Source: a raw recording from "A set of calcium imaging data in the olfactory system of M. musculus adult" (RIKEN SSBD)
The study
Two-photon calcium imaging in the olfactory system of living adult mice, from sensory neurons to mitral/tufted (M/T) cells. The collection was made to compare activity during nasal airflow (natural breathing, artificial sniffing or continuous flow) and during odors at several dilutions.

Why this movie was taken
It is one of a series of short scans of the dorsal olfactory bulb in an anesthetized mouse, filming GCaMP3 (brighter when calcium rises) in M/T cell dendrites in glomeruli. No odor is listed; sniff times and the airflow condition are not given. Several scans share this caption, so its place in the series is unsure. Both panels show the same 509 x 56 µm strip (0.66 µm per pixel). Top: fluorescence, gray, lightly smoothed. Bottom: dF/F against the whole-movie mean, blurred by 5 µm: black no change, red to yellow to white increases, blue to cyan decreases. 120 frames, 0.061 s apart, 0.0 to 7.3 s. Motion and bleaching are not corrected and detector offset is not subtracted, so slow drifts or shifts need caution. The recording may be uneventful.

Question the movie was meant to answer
Without a listed odor, does calcium signal in M/T dendrites change over these seconds, and if so where and with what timing?

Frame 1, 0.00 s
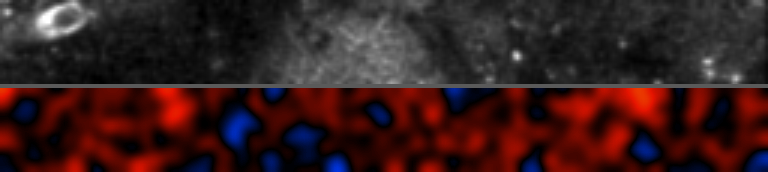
The strip crosses the surface of the olfactory bulb, where each glomerulus gathers axons from sensory neurons sharing one odorant receptor. Those axons release glutamate onto the apical tufts of mitral and tufted cells, and calcium enters the tufts through synaptic receptors and voltage-gated channels, brightening GCaMP3. Periglomerular and short-axon cells restrain this drive. In other work, some sensory neurons also respond to the pressure of airflow, so sniffing alone can rhythmically excite some glomeruli. With no odor listed, this scan asks whether calcium in the tufts changes anyway, and whether it does so in one glomerulus or several.

The tangled, fine-textured neuropil in mid-strip, roughly 110 µm across, is probably one glomerulus packed with labelled dendrites. The bright ring at one end is probably a projection-neuron body whose nucleus excludes the sensor; its brightness could mean high expression or resting calcium. At about 35 by 24 µm it is large for a tufted cell, whose body is usually 10 to 20 µm (PMC11881907), so the outline may include a dendrite base, or its identity may be wrong. The scattered puncta may be dendrite cross-sections.

The dendrites appear near baseline: the mid-strip glomerulus shows only weak, patchy dF/F that does not follow its outline. The mild excess elsewhere extends into dim tissue, so noise and early, unbleached fluorescence explain it better than synaptic activation. One frame cannot reveal a rhythm.

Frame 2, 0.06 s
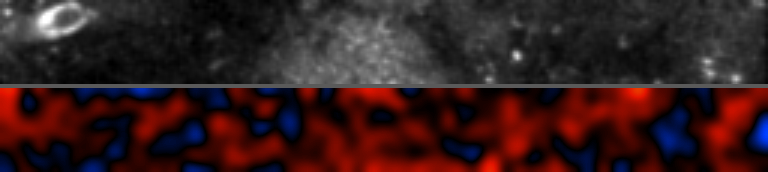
The dendrites show no resolvable calcium event over this 61 ms step. The patches of dF/F rearrange almost completely, and several switch from above to below the mean within one frame, as near the puncta at the far end from the ring-shaped cell. Calcium bound to GCaMP3 cannot explain such reversals: in other work the sensor takes hundreds of milliseconds to dim after neurons stop firing, so a real tuft response should persist in the same place over several frames. Photon noise in dim tissue is the likelier source.

The mid-strip glomerulus now carries somewhat more continuous positive dF/F, but the signal remains weak and spills past its border. Shared sensory input could begin this way, since sister tufts in one glomerulus receive the same receptor's axons, but only persistence and growth within that outline would support it. The ring-shaped cell and puncta keep their brightness, giving no sign of somatic firing.

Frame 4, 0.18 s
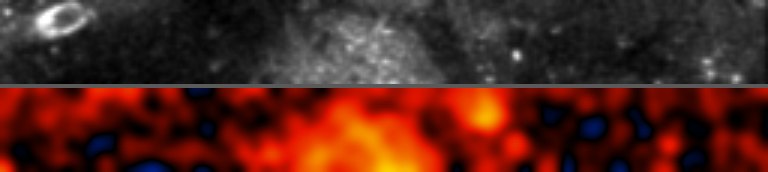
The mitral and tufted dendrites in the mid-strip glomerulus have begun a calcium rise. dF/F climbs across most of this neuropil by 0.12 s and strengthens by 0.18 s, now following the glomerulus's outline and persisting, as the last note required of a real response. Dendrites of sister cells rising together fit a shared burst of glutamate from their sensory axons, probably amplified by dendritic excitation within the tuft.

A separate patch about 25 µm wide, in dim neuropil beside the glomerulus, rises within the same frame. It may be the edge of another glomerulus. Onsets within 61 ms suggest a common drive; airflow from a sniff is a candidate, but no sniff trace confirms it, and spontaneous network bursting remains possible.

The puncta hold position and neither glomerular border darkens, which argues against tissue movement. The ring-shaped cell shows only weak, patchy dF/F, so the activation is selective rather than bulb-wide.

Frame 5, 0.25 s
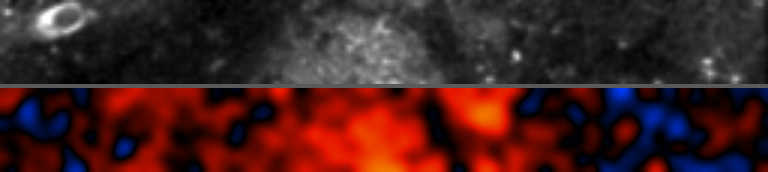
The mitral and tufted dendrites of the mid-strip glomerulus still hold raised calcium, but the rise has stopped growing. Their dF/F stays within the glomerular outline and is weaker than at 0.18 s, near 11% against 15%, while the neighbouring patch slips less, from about 17% to 14%, and remains in place. Holding position for several frames supports real tuft activation in both. The drive from sensory axons has probably slackened, perhaps as glutamate release ends and periglomerular inhibition catches up.

I would not call this recovery yet. Tissue around the ring-shaped cell and toward the far puncta also slips, partly below the mean, but the dim tissue between these sites keeps its level, so a uniform brightness dip does not explain the loss. Calcium leaving the dendrites can: GCaMP3 releases calcium with a time constant near 0.2 s at body temperature in solution (PMC4630588), so a visible loss over 61 ms is possible. The negative patches at the ring-shaped cell's edge are new and weak, so noise or a slight shift explains them better than inhibition. The contrast between active glomerulus and quiet surroundings survives, keeping the response local.

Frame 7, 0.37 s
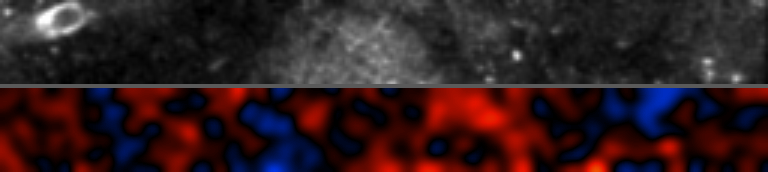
The mitral and tufted dendrites of the mid-strip glomerulus are losing their calcium signal: dF/F weakens and fragments by 0.31 s, then sits close to the mean by 0.37 s. Tissue around the ring-shaped cell and far puncta shows no matching fall, so the loss belongs to the dendrites. Sensory glutamate release has probably subsided, letting pumps and exchangers clear calcium; periglomerular inhibition may help, but is not seen here.

The neighbouring patch fades later and remains mildly raised, near 8%. It may belong to a separate glomerulus with longer-lasting input, so the two may share an onset without sharing a time course.

The fall takes roughly 0.2 s from the strongest signal. That is brisk but within reach of GCaMP3, which dims in about 0.22 s in beating heart cells (PMC4630588), so sensory drive must have stopped abruptly if calcium alone is responsible. Reaching the whole-movie mean is also not necessarily reaching rest. The weak negative patches at the glomerulus's edge are not convincing inhibition. One brief transient cannot establish a sniff rhythm; a repeat in the same places would.

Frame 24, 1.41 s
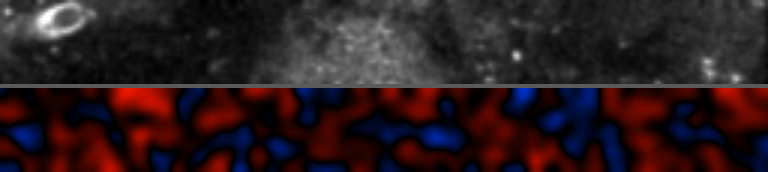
The mitral and tufted dendrites of the mid-strip glomerulus now pulse repeatedly, with three more shared calcium rises in the same place. Their dF/F peaks near 0.55 s at about 8%, weakly near 0.92 s, and again near 1.29 s, with lows at 0.43, 0.80 and 1.10 s before fading by 1.41 s. The spacing of about 0.37 s is already regular, as expected if sensory axons deliver one glutamate volley per breath or sniff. Each rise takes about two or three frames and each fall three or four, the asymmetry expected of fast calcium entry and slower clearance. Since the lows fall below the movie mean, that mean sits above this glomerulus's resting level, so they need not mean active inhibition.

The neighbouring patch does not repeat clearly; it drains slowly to near the mean by about 0.8 s. A second site, in dim neuropil before the far puncta, rises from 0.92 s to about 10% by 1.04 s, stays high through the glomerulus's low and next peak, and fades by 1.41 s. Its independent timing suggests separate input and argues against a strip-wide brightness change. The puncta and ring-shaped cell hold position, though breathing-linked focus shifts remain possible.

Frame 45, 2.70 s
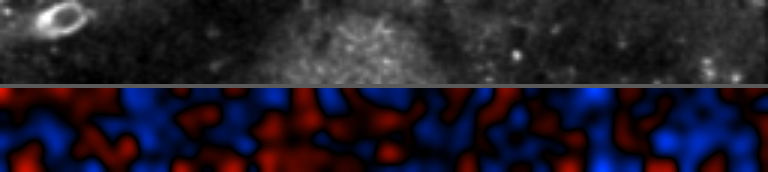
The mitral and tufted dendrites of the mid-strip glomerulus keep swinging together between higher and lower calcium signal. Their dF/F peaks near 1.66 and 2.02 s, is raised again at 2.33 and 2.39 s, breaks up by 2.45 s, is lowest across most of the glomerulus near 2.58 s, then returns to patchy values slightly above the mean by 2.70 s. The troughs spare the ring-shaped cell and most tissue beyond the glomerulus's border, so the swing remains local. This strengthens the case for shared, recurring sensory drive, with calcium partly cleared between bursts.

The interval of roughly 0.36 s, about 2.8 per second, suits breathing in an anesthetized mouse, reported at 2 to 4 per second (PMC7378796), probably acting through airflow-sensitive axons. The falls last about 0.2 s, which GCaMP3 can follow, so their speed does not require an artefact; breathing can still shift focus slightly.

Both the peaks and the lows sink over this interval. Dim tissue outside the glomerulus is also more often below the mean than at 1.41 s, so bleaching or drift explains much of the decline better than widespread inhibition.

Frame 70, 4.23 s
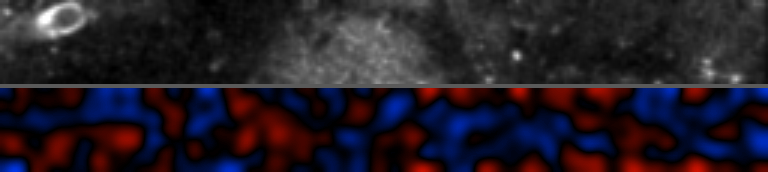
The mitral and tufted dendrites of the mid-strip glomerulus still alternate between higher and lower calcium signal, with no lasting change in level since 2.70 s. Their dF/F peaks near 3.07 and 3.50 s and is raised at 3.80 to 3.86 s, reaches a trough centred on the glomerulus at 4.05 s, then returns only to patchy values around the mean by 4.17 to 4.23 s. The beat stays near 0.36 s while its size varies: the swing into the 3.8 s peak, about 14%, is twice the swing into the weak one at 4.17 s. Pulsed sensory input, perhaps airflow-driven, remains the best candidate, with fewer axons or less glutamate recruited in a weak cycle.

Dendrites in the dim neuropil before the far puncta may be slightly raised from 3.86 to 4.11 s, through that trough, and are lower by 4.17 s. At about 4% this is near the noise and much weaker than their rise around 1.1 s, so it only hints at another glomerulus with later or longer-lasting input.

At 3.86 s the rise spills a little toward the ring-shaped cell, perhaps through dendrites at the glomerulus's margin. Noise adds to single-frame changes, and focus shifts could, but the ring-shaped cell does not beat with the glomerulus.

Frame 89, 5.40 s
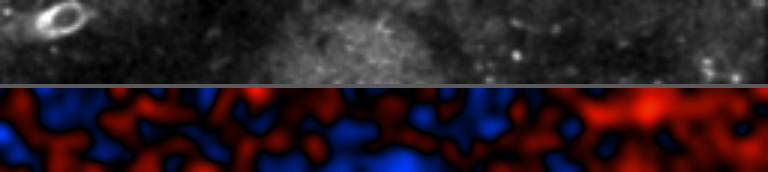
The mitral and tufted dendrites at the far puncta have produced their strongest calcium rise so far. Their dF/F is near the mean at 5.03 s, jumps across the neuropil around the puncta by 5.09 s, peaks near 8% at 5.15 s and has declined by about half, still raised, at 5.40 s, while that dim neuropil also brightens in the raw signal. A fast onset with a slow decline suits GCaMP3 and suggests a burst of sensory glutamate reaching another, partly framed glomerulus. The site before the puncta climbs more gradually and peaks near 9% at 5.34 s, about as high as near 1.1 s, so a neighbouring set of tufts may join later.

The mid-strip glomerulus keeps its own timing. Its dendrites peak near 4.54 and 4.91 s, with the deepest low yet between them at 4.78 s, reach another low at 5.15 s, are weakly raised at 5.28 to 5.34 s, then turn patchy. Because this beat was under way before the far end rose, lateral inhibition from the far site need not explain the 5.15 s low. Its recovery while the far end stays high argues against simple tissue tilt.

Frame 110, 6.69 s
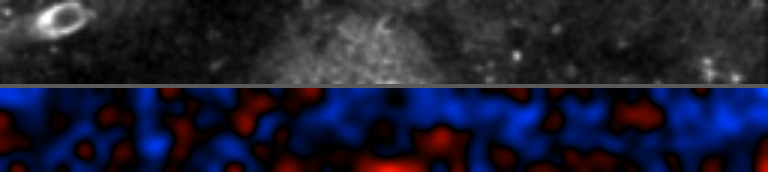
The mitral and tufted dendrites of the mid-strip glomerulus produce three more brief, shared calcium rises, the last one of their clearest. Their dF/F peaks near 5.64 and 6.01 s, is patchy and mostly below the mean at 6.32 s, jumps across the glomerulus by 6.38 s, peaks at 6.44 s, fragments by 6.56 s and is low again by 6.63 s. This suits short volleys from their common sensory axons, perhaps once per breath.

A small patch of dim neuropil between the ring-shaped cell and the glomerulus also rises, near 5.7, 6.1 and 6.5 s, slightly after each glomerular peak. It may be the edge of another glomerulus following the same rhythm at a later phase.

The far-end dendrites lose the rise seen at 5.40 s gradually: those before the puncta stay raised to about 5.9 s, while those at the puncta reach the mean near 5.65 s and rise briefly again near 5.95 s. All are below the mean by 6.32 s, so their input is probably slower or occasional rather than locked to the same pulses. Being below the mean may be rest plus bleaching, not inhibition.

The mid-strip excess vanishes within about 0.2 s, which GCaMP3 can follow if input stops abruptly. A focus shift could affect mainly this neuropil, but the ring-shaped cell and puncta show no matching change.

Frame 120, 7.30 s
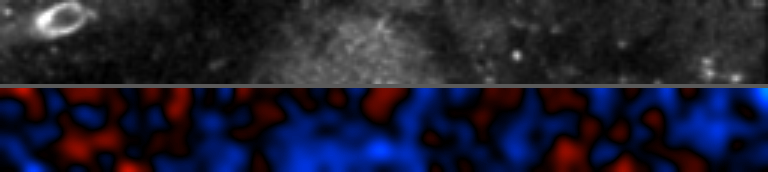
The mitral and tufted dendrites of the mid-strip glomerulus complete two more shared calcium pulses. Their dF/F is high at 6.75 to 6.81 s, the larger of the two, then mostly below the mean at 6.93 to 6.99 s, recovers in one part of the glomerulus at 7.05 s, covers most of it at 7.12 and 7.18 s, breaks up by 7.24 s and is low again at 7.30 s. Lows near 6.63, 6.96 and 7.30 s are about a third of a second apart, close to the 0.36 s seen throughout, so a breathing-paced volley from the shared sensory axons is probable.

The far-end dendrites stay mostly below the mean, so their earlier, longer rise was not part of each pulse.

So without a listed odor, calcium appears to change in pulses at one glomerulus and more slowly at the far end. The rise spreads a little toward the ring-shaped cell at 7.12 s, but the ring itself does not pulse. The pulses rise faster than they fall and GCaMP3 can follow them, which favours calcium. Breathing-linked focus shifts would keep the same rhythm, so a sniff trace and a motion control are still needed to exclude a contribution.

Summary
Each glomerulus pools axons from sensory neurons sharing one odorant receptor. Their glutamate depolarises the mitral and tufted dendrites, calcium enters, and GCaMP3 brightens. Dendrites in the mid-strip glomerulus brightened together at 0.12 to 0.31 s, most strongly near 0.18 s at about 15%, as expected if they share input. Neuropil just beside it joined that pulse and faded over about half a second.

The glomerulus then kept pulsing to the end: 20 peaks in 7.3 s, about 0.365 s apart (2.7 per second). After the first, largest pulse the swing from low to peak was 7 to 15%, varying from cycle to cycle without a lasting trend. Neuropil between the ring-shaped cell and the glomerulus followed the same rhythm weakly and slightly later. Far-end dendrites instead made slower rises: near 0.92 to 1.4 s before the puncta, and from 5.09 s at the puncta, lasting to about 5.9 s before them. The ring-shaped cell, probably a projection-neuron body although large for a tufted cell, showed no convincing calcium event. Breath-paced sensory input, with calcium partly cleared between volleys, is the likeliest cause of the pulses.

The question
Largely answered for where and when. The GCaMP3 signal does change without a listed odor: rhythmically in the mid-strip glomerulus, and as slower events in far-end dendrites (1.04 to 1.29 s and 5.09 to 5.40 s) that outlast its cycles. The regular repeats argue against random noise, and the differing sites argue against a uniform brightness change. The cause is less certain. The rate lies within the 2 to 4 per second reported for breathing in anesthetized rodents (PMC7378796), though slower breathing occurs in other preparations (PMC3610170), and artificial sniffing is not excluded. The tissue does sway at the same rate, but by only about 0.1 µm along the strip, while the ring-shaped cell and puncta barely change brightness. Two other scans of the series carry a similar rhythm, and in one a pulsing glomerulus abuts a quiet one, which simple motion would not easily produce. The falls of about 0.2 s are compatible with GCaMP3 (PMC4630588). Calcium is therefore likelier than focus, but no sniff trace or axial motion control settles it.

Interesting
1. The glomerular pulses change size while keeping their pace: the swing into the 3.8 s peak is twice the next. Changing breath depth, presynaptic inhibition or sensory adaptation could rescale each volley, and noise adds some scatter. I am confident in the pace and less sure what sets the size. Record airflow, image axons and dendrites together, block GABA-B receptors, and check focus with a calcium-insensitive red marker.

2. The far-end dendrites hold rises longer than one mid-strip cycle. The site before the puncta did so twice at similar strength, near 1.1 and 5.3 s, so this recurs but without the fast beat. They may receive slower or occasional input, or burst spontaneously. I am moderately confident that calcium rose. Longer scans with controlled airflow, then naris closure, would test whether the events need nasal input.

3. The neuropil beside the glomerulus joins the first strong pulse at about 17%, but later follows the rhythm by only about 1%. It could be another glomerulus with a higher airflow threshold, or one reached only by strong lateral excitation. The first pulse also comes just after scanning begins, and some sites in the two other scans start with a large early rise, so a response to scan onset is possible. My confidence is low. Graded airflow steps, a delay between laser onset and recording, and volume imaging to trace its borders would distinguish these.

